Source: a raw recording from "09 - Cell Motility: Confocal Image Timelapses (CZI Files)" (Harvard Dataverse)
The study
Live cells with a constitutive red reporter were imaged hourly in hydrogels (3D culture inferred) under three conditions, Control, Stiff and CondMed (inferred: untreated, gel stiffening, conditioned medium). Each had three gels and three fields per gel, in four sessions between 2 and 74 h. Species, cell type, gel composition, the meaning of hour 0, and treatment timing and dose are not stated.

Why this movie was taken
It is one field of a routine collection for tracking cell motility, not chosen for any event: Stiff, gel 3, field 3, last session. Both panels show the same 639 µm field (10x/0.30, 1.07 µm/pixel). Left, grey: red reporter, maximum projection of 27 planes (nominal step 5.67 µm), so depth is lost. Right: the same signal in red over one middle brightfield plane, used by the authors to track gel drift. Ten frames, 1 h apart, labelled 65-74 h (file clocks suggest up to 1 h earlier). Drift in xy and focus is uncorrected: shared motion is gel or stage drift, and cells can brighten or fade by changing depth. Brightest parts saturate. Objects without red may lie outside the imaged depth; large round outlines are unidentified.

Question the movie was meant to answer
How, if at all, do the cells move or change shape relative to the gel over these hours?

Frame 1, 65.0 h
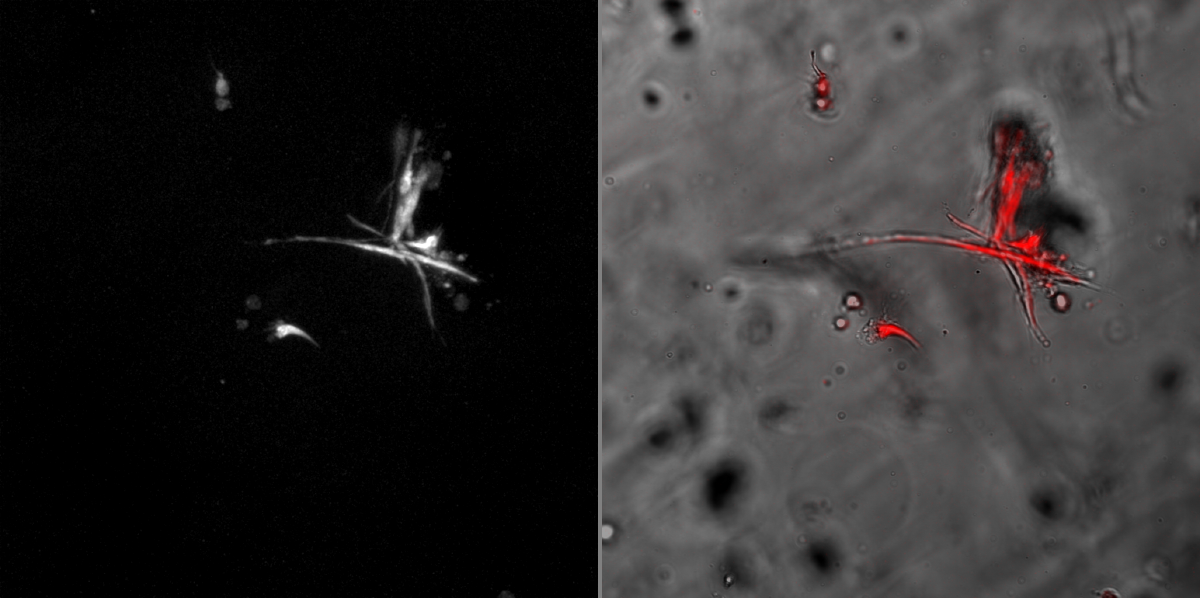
These cells live inside a hydrogel, where movement normally depends on actin-driven protrusions, adhesions that grip the surrounding network, and actomyosin contraction that pulls the body along. In dense gels generally, a cell must also degrade the mesh, push it aside or follow an existing gap, so stiffening can hinder advance even while giving adhesions firmer support. The movie probes whether cells in this stiffened gel still extend, retract or travel. The constitutive reporter fills the cells and shows their shape, but says nothing directly about force or signalling.

By 65 h several cells have already spread into long, thin, mesenchymal-like forms. One slender cell or end-to-end chain reaches roughly 230 µm and crosses a thick bundle and several finer processes at a common hub. The cells probably touch there, but the depth projection could also overlay cells at different levels. Nearby, a solitary cell about 60 µm long is strongly polarised, with a bulky, ragged end and one tapering, curved process; which end leads cannot be told yet. Another small cell stays compact with a thin process. Dim round bodies beside the spread cells may be rounded cells or fragments of dying ones. The shapes show earlier spreading, not current migration.

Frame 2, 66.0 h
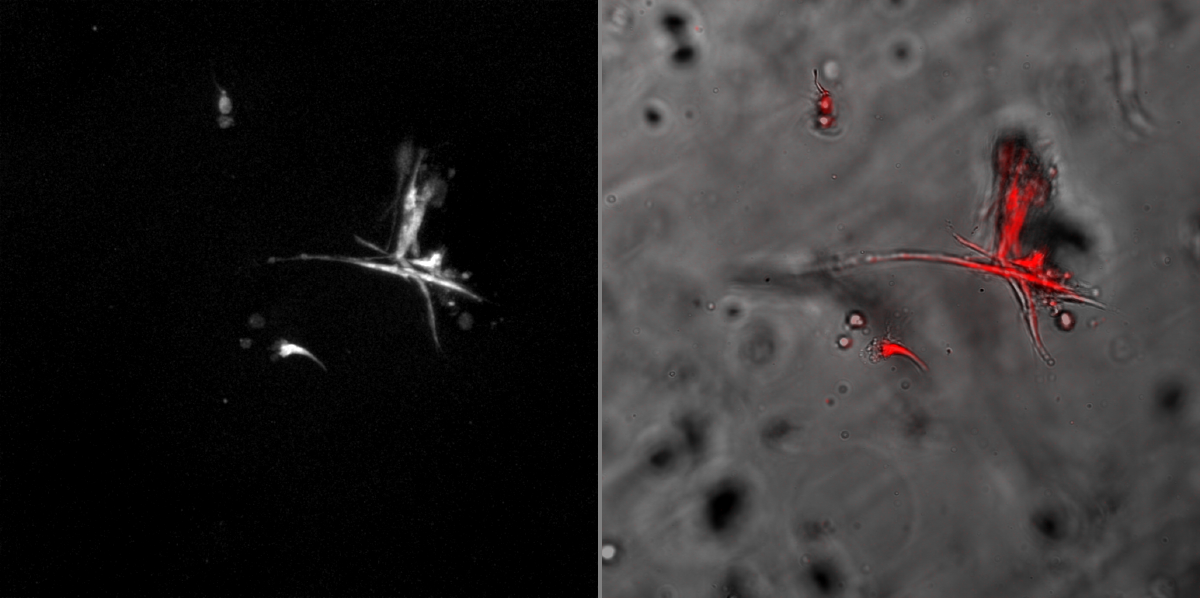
The cells held their positions in the gel over this hour. Everything in the field shifted together by about 20 µm, including spread cells, dim round bodies and gel debris, so this is gel or stage drift rather than migration. Relative to nearby debris, the long process, the hub's side branches and the compact cell's thin process stay in place to within a few micrometres.

The solitary polarised cell is the one possible exception. Its tapered tip sits about 5 µm farther from its ragged end than before, while that end keeps its beaded edge and fine radiating threads. This could be slow extension or a small change in tilt or depth, so its direction of travel remains unsettled.

The network probably holds these cells through adhesions, physical confinement or both. Protrusions and retractions that balance within the hour would be missed, and stability alone does not show that stiffening caused the arrest.

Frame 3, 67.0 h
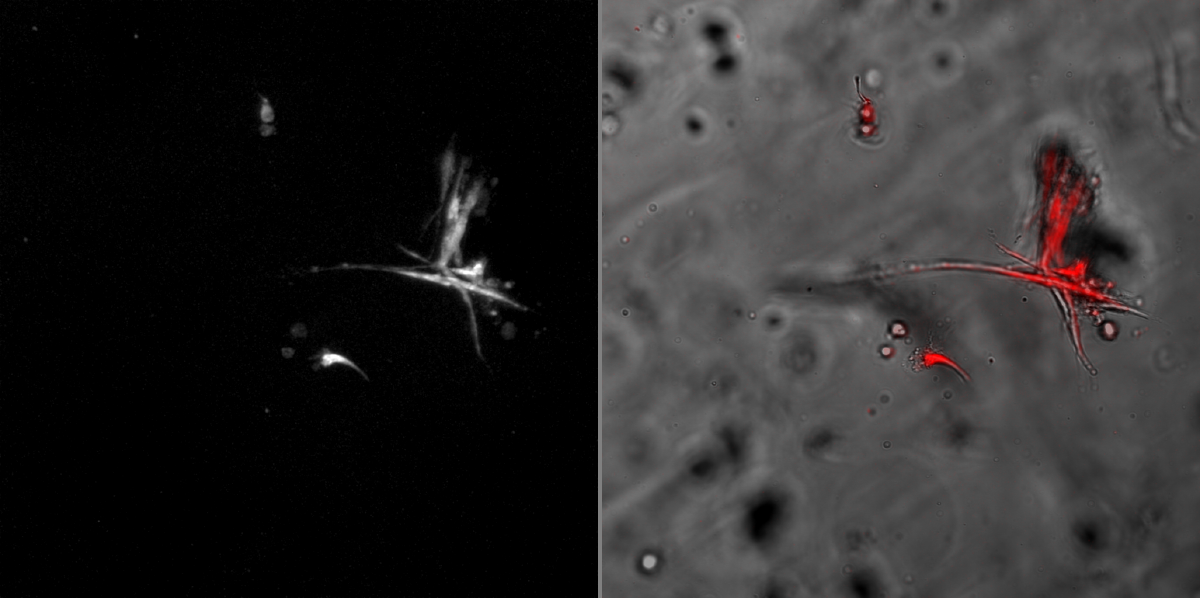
The cells again stay anchored while the gel carries them: spread cells, dim round bodies and debris all shift together by about 45 µm. Once that shared shift is removed, the hub, its side branches, the beads on the long process and the compact cell stay within a few micrometres of where they were. The solitary polarised cell keeps the few micrometres its tapered tip had gained but adds no more. If that gain was extension, it was a single small step that has since been held, not the start of a steady advance; a change in tilt is still possible.

The thick bundle now shows a sharper, spindle-shaped strand reaching roughly 15 µm farther beyond its upper end, and faint reporter appears past the beads on the long process. Both probably reflect a change in depth rather than growth: brightfield already showed the long process continuing there an hour ago, and several neighbouring strands sharpened together. This makes the thick bundle look like several elongated cells or processes lying side by side, perhaps sharing contacts or a path through the gel.

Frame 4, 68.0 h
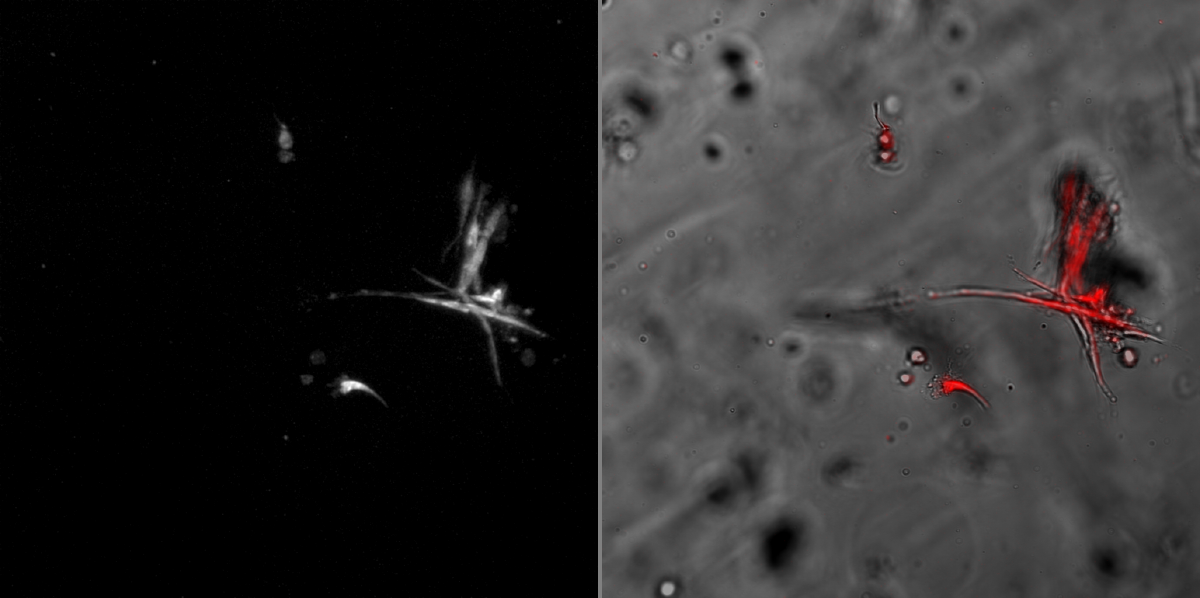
The cells remain held in place for a third hour. Spread cells, dim round bodies and debris all move together by about 35 µm, so the gel is carrying them, and after removing that shift the hub, the long process and the compact cell show no clear displacement. The solitary polarised cell also keeps its length and curve, so its early small gain has not built into an advance.

One thin side branch on the hub reaches about 4-5 µm farther out than an hour ago, but only back to where it ended at 65 h. That fits a small fluctuation, or the tip's faint reporter coming in and out of detection, better than sustained protrusion. The bundle's upper strand and the faint reporter past the long process's beads persist without clear lengthening, as expected if depth, not growth, revealed them.

Reporter dims by roughly a tenth in all the cells together, probably an imaging change. Beyond that, the thread joining the long process's shaft to its bead has faded steadily since 65 h, so this stretch is probably thinning, although brightfield still shows it continuous. The cells keep their elongated shapes without net travel. Stable adhesions or confinement by the network could explain this, but neither is visible here.

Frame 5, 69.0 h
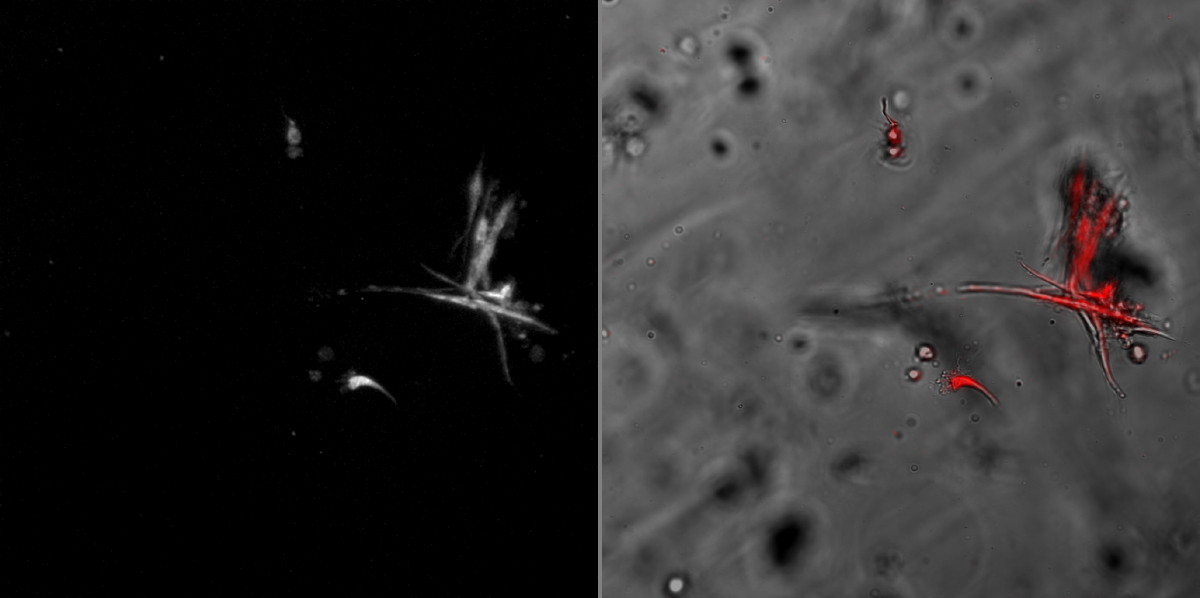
The outer part of the long process is thinning, and its filled shaft now ends short of the bead it used to reach. With the shared drift of about 10 µm removed, the reporter-filled shaft ends roughly 20 µm closer to the hub, with a blunt tip, and brightfield outlines the same end. The bead stays at its former place, and finer beads remain beyond it.

This hour completes a gradual loss. Relative to the hub, reporter in the stretch between shaft and bead has dropped to under half its 65 h level, falling each hour, while the bead has kept its share. Cytoplasm draining out of a narrowing process would do that and leave beads behind. Retraction, with the tip losing grip and actomyosin drawing the shaft in, or local breakage, could give the same gap. A strand too thin to detect may still cross it, especially as the reporter has been dimming in every cell and faint signal is now near the display floor; a tilt out of the focal plane could blur the brightfield outline.

The hub, lower branch, solitary cell and compact cell hold position, so this is a local change in one process rather than travel of a cell body. The upper-left side branch shows no convincing further growth.

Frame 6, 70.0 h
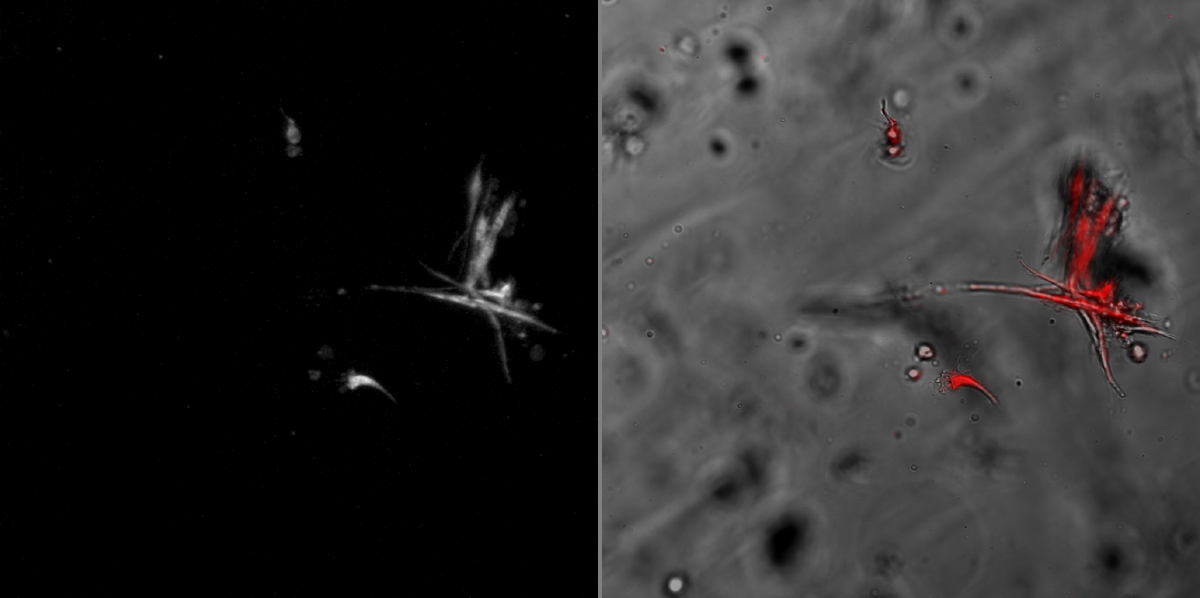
The cells stay put in an hour when the gel itself barely drifts, which makes this the cleanest test so far. The hub, lower branch, compact cell and solitary polarised cell all keep their places and tips to within a few micrometres, so any migration is slower than that or reverses within the hour.

The long process's sharply outlined shaft ends about 10 µm closer to the hub, but in brightfield a faint, blurred segment now spans much of the gap to the nearest bead, which has not moved. Reporter in the gap is no longer detectable. That is weak evidence for a break, because reporter has dimmed in every cell together and the background now sits at the display floor, where a thin thread would be lost. A continuous but narrowed strand, partly tilted out of focus, fits the blurred segment better than a shaft collapsing freely toward the hub. The immobile bead suggests that the distal material is still held by the gel, probably through adhesion or entrapment.

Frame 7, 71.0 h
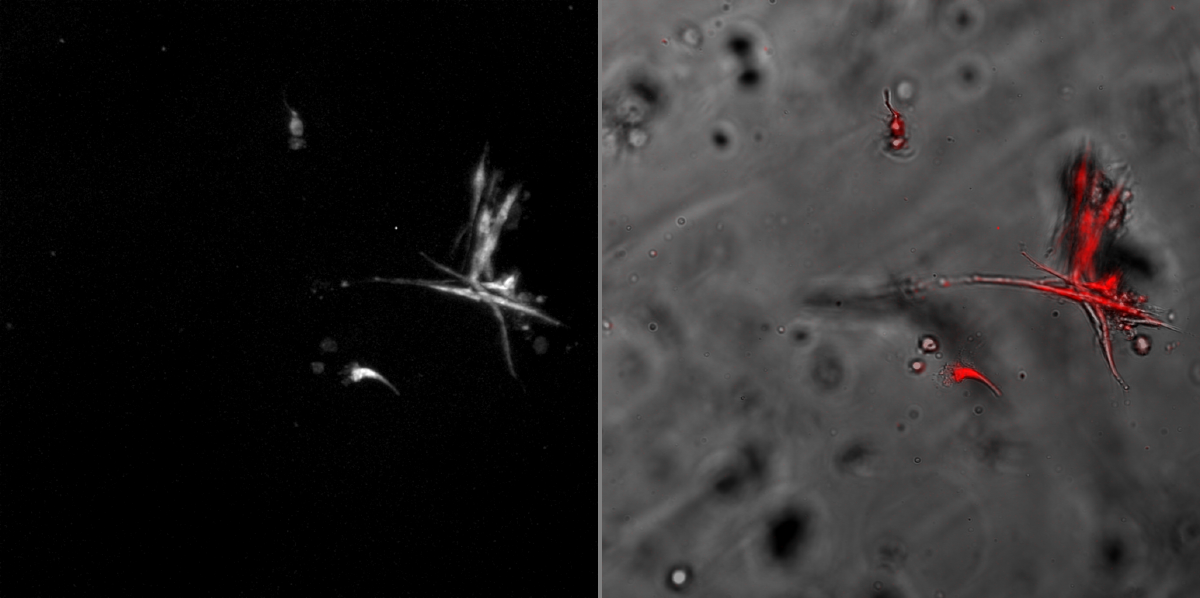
The cells remain anchored, and the retraction suspected in the long process does not build into a collapse. Once the shared gel drift of about 8 µm is removed, the shaft's brighter part ends within about 5 µm of where it did, close to measurement error. The bead beyond it has moved only with the gel, and faint reporter again leads toward it. All the cells brighten by about a fifth this hour, so the thread's return is partly better detection, but brightfield independently shows a thin outline running to the beads. Together these favour a thinned, beaded process still held along its path over a clean break, possibly because cytoplasm drained from it while its distal adhesions or trapped material held. The more distal beads gain about twofold relative to the hub, through either a change in depth or reporter collecting there.

The bundle's upper strand looks sharper and about 5 µm longer, and faint reporter now reaches the lower branch's tip. Brightfield already showed that branch tip an hour ago, so there the reporter gain is better detection, not growth; a depth change could likewise explain the bundle. The upper-left branch, solitary cell and compact cell show no clear advance.

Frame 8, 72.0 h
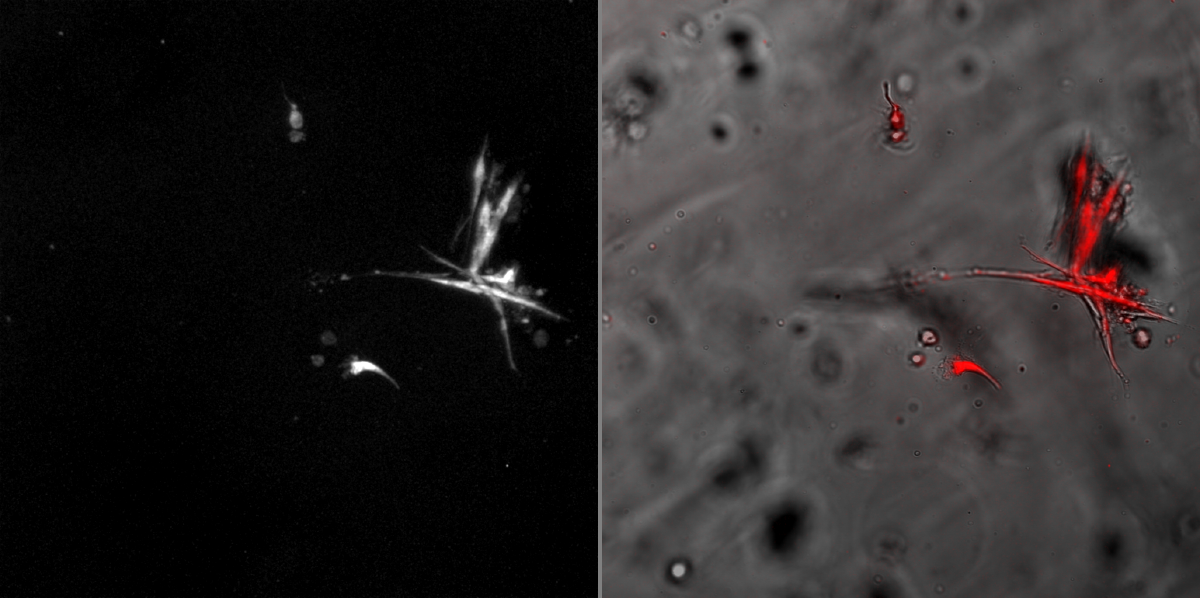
The cells stay anchored, and the long process now looks stabilised rather than retracting. The gel and everything in it drifted together by about 8 µm. With that removed, the swelling at the end of the process's brighter shaft and the bead beyond it keep their places and spacing, and a faint reporter thread still links them. This further favours a thinned, beaded but intact process over a break. A process under unopposed contraction should keep shortening, so distal adhesion or entrapment is probably balancing tension, unless tension has simply fallen.

The lower branch loses the faint reporter near its tip, but brightfield still shows that tip in place, so it has not retracted. A brighter patch midway along it could be cytoplasm shifting within the branch or a small change in depth. The bundle's upper strand shows no clear further extension, so last hour's apparent gain did not develop into growth. The solitary cell and the compact cell keep their shape and position.

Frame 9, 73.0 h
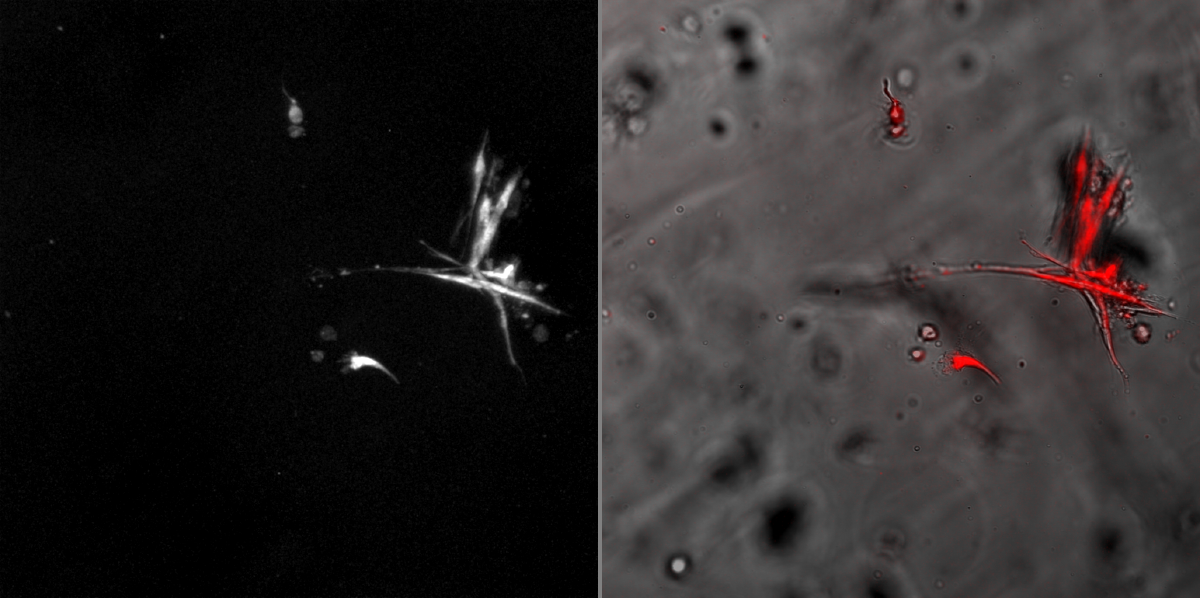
The cells stay anchored for another hour, and the clearest change is that reporter again fills the lower branch to a fine tip. Cells and gel debris drift together by about 5-7 µm. With that removed, the hub, the bundle's upper strand, the upper-left branch, the solitary cell and the compact cell keep their positions and shapes.

The lower branch's brighter shaft ends about where it did, but a hair-thin extension now continues roughly 25 µm beyond it. Most of this was already outlined in brightfield, so depth or better detection probably explains its return, as it did at 71 h. Its tip may lie several micrometres farther out, which would fit slow protrusion, but the gain is too small to count as growth yet.

The long process keeps its swelling and distal bead at the same spacing, still joined by faint reporter. It therefore remains thinned but continuous, and its distal end is probably still gripped or trapped by the gel.

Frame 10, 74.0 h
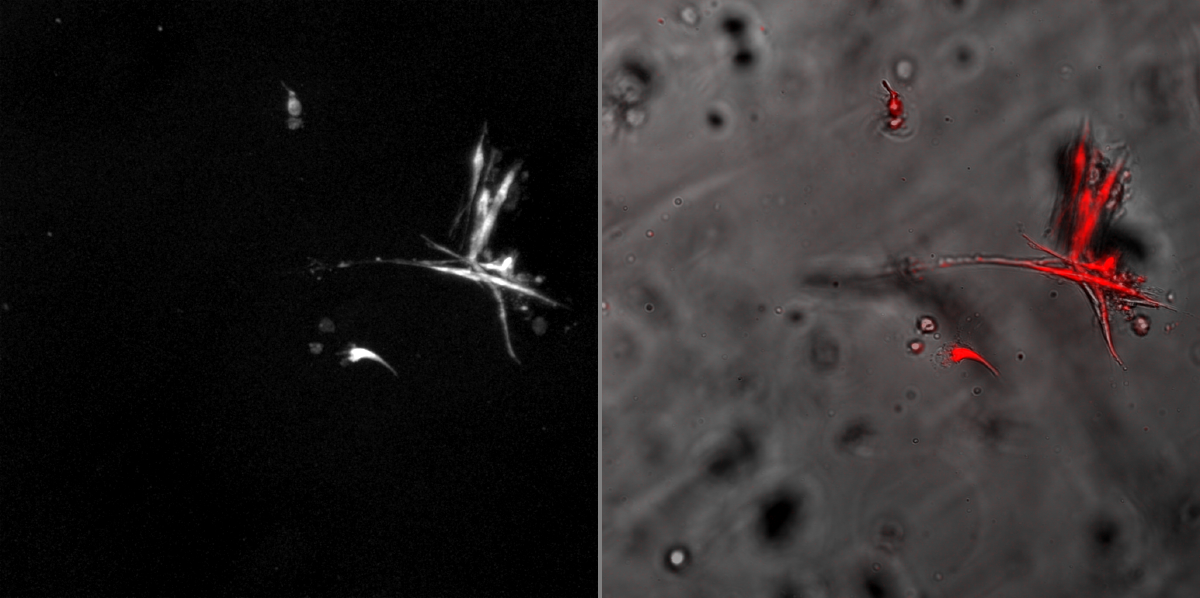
Two fine processes on separate cells shorten in this last hour, while the cell bodies stay put. The compact cell's thin process loses its outer half: its tip now lies about 10 µm nearer the body, and brightfield shows the same shortening with a sharply outlined new end. The body is no dimmer and has not moved against the round body attached to it, so this is probably true retraction rather than a loss of depth.

The hub's lower branch loses the hair-thin reporter beyond its tip, which retreats roughly 13 µm. The faint outline of that tail also disappears in brightfield, but the bead at the branch's outlined end stays in place. Meanwhile the end of the filled shaft brightens, as if cytoplasm from the tail had been drawn back. The possible outward gain at 73 h therefore did not last, but the main branch itself has not withdrawn.

Weak distal grip with actin disassembly or actomyosin pull could explain both, and their coincidence could be chance or a shared disturbance; nothing here reports force. The shared gel drift of about 8 µm carries everything. The hub, upper strand, solitary cell and the long process's swelling and bead hold position.

The cells thus show no clear net travel, only local adjustment of their processes. Adhesion or confinement probably anchors them, but this field alone cannot attribute that to stiffening.

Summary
These cells had already spread inside the gel by 65 h, and over the next nine hours they held their ground. Moving in a gel normally requires protrusion, grip and contraction, plus a passable or degradable mesh. Here the gel drifted by tens of micrometres, mostly before 69 h, and carried cells, round bodies and debris together. It also stretched by a few percent, probably swelling or relaxing, so the hub and the compact cell were carried about 5 µm apart without crawling.

The long process thinned and beaded. Relative to the hub, its outer shaft lost about half its reporter between 65 and 74 h, and the thread to its bead faded steadily to a minimum at 70 h, while the beads kept or gained theirs and stayed in place. Reporter dimmed in every cell until 70 h and then recovered, as it did in other gels of this session, so the thread's disappearance and return are partly detection. The lower branch slowly filled with reporter toward a tip already outlined at 65 h. The bundle's upper strand probably came into focus rather than grew.

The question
The movie answers this partly. Relative to the gel, no cell body clearly travels between 65 and 74 h: the solitary and compact cells keep their offsets from neighbouring round bodies to within about 1 µm. Shape changes are confined to processes. The solitary cell's tip extends about 5 µm by 66 h and holds; the long process thins; and at 74 h the compact cell's process loses about 10 µm and the lower branch its hair-thin tail. Depth could explain some of these, least easily the compact cell's retraction. Movement along the optical axis, or reversed within an hour, would be missed. Cells in one control field of the same session also stayed in place, so the arrest need not be due to stiffening.

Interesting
1. The long process becomes beaded while its distal beads stay fixed in the gel. This could mean that membrane tension or cytoskeletal loss thinned it while adhesions or entrapment held its end. I am fairly sure of the beading, less of the cause. Faster 3D imaging with membrane, actin and adhesion markers, plus laser cutting of the shaft, would test it.

2. The thick bundle resolves into parallel spindle-shaped strands meeting the other processes at a hub. Cells may share a path or align through contact, though projection could exaggerate this. I am fairly sure of several strands, unsure of contact. Nuclear and junction labels in full stacks, with matrix imaging, would distinguish the options.

3. The solitary cell keeps a beaded, ragged end and one tapered process without advancing after its first small extension. The beads could be blebs, retraction remnants or debris, and the cell may be polarised yet stalled. I have low confidence in any one. Membrane and death markers, with bead-based traction measurements and local gel softening, would test it.

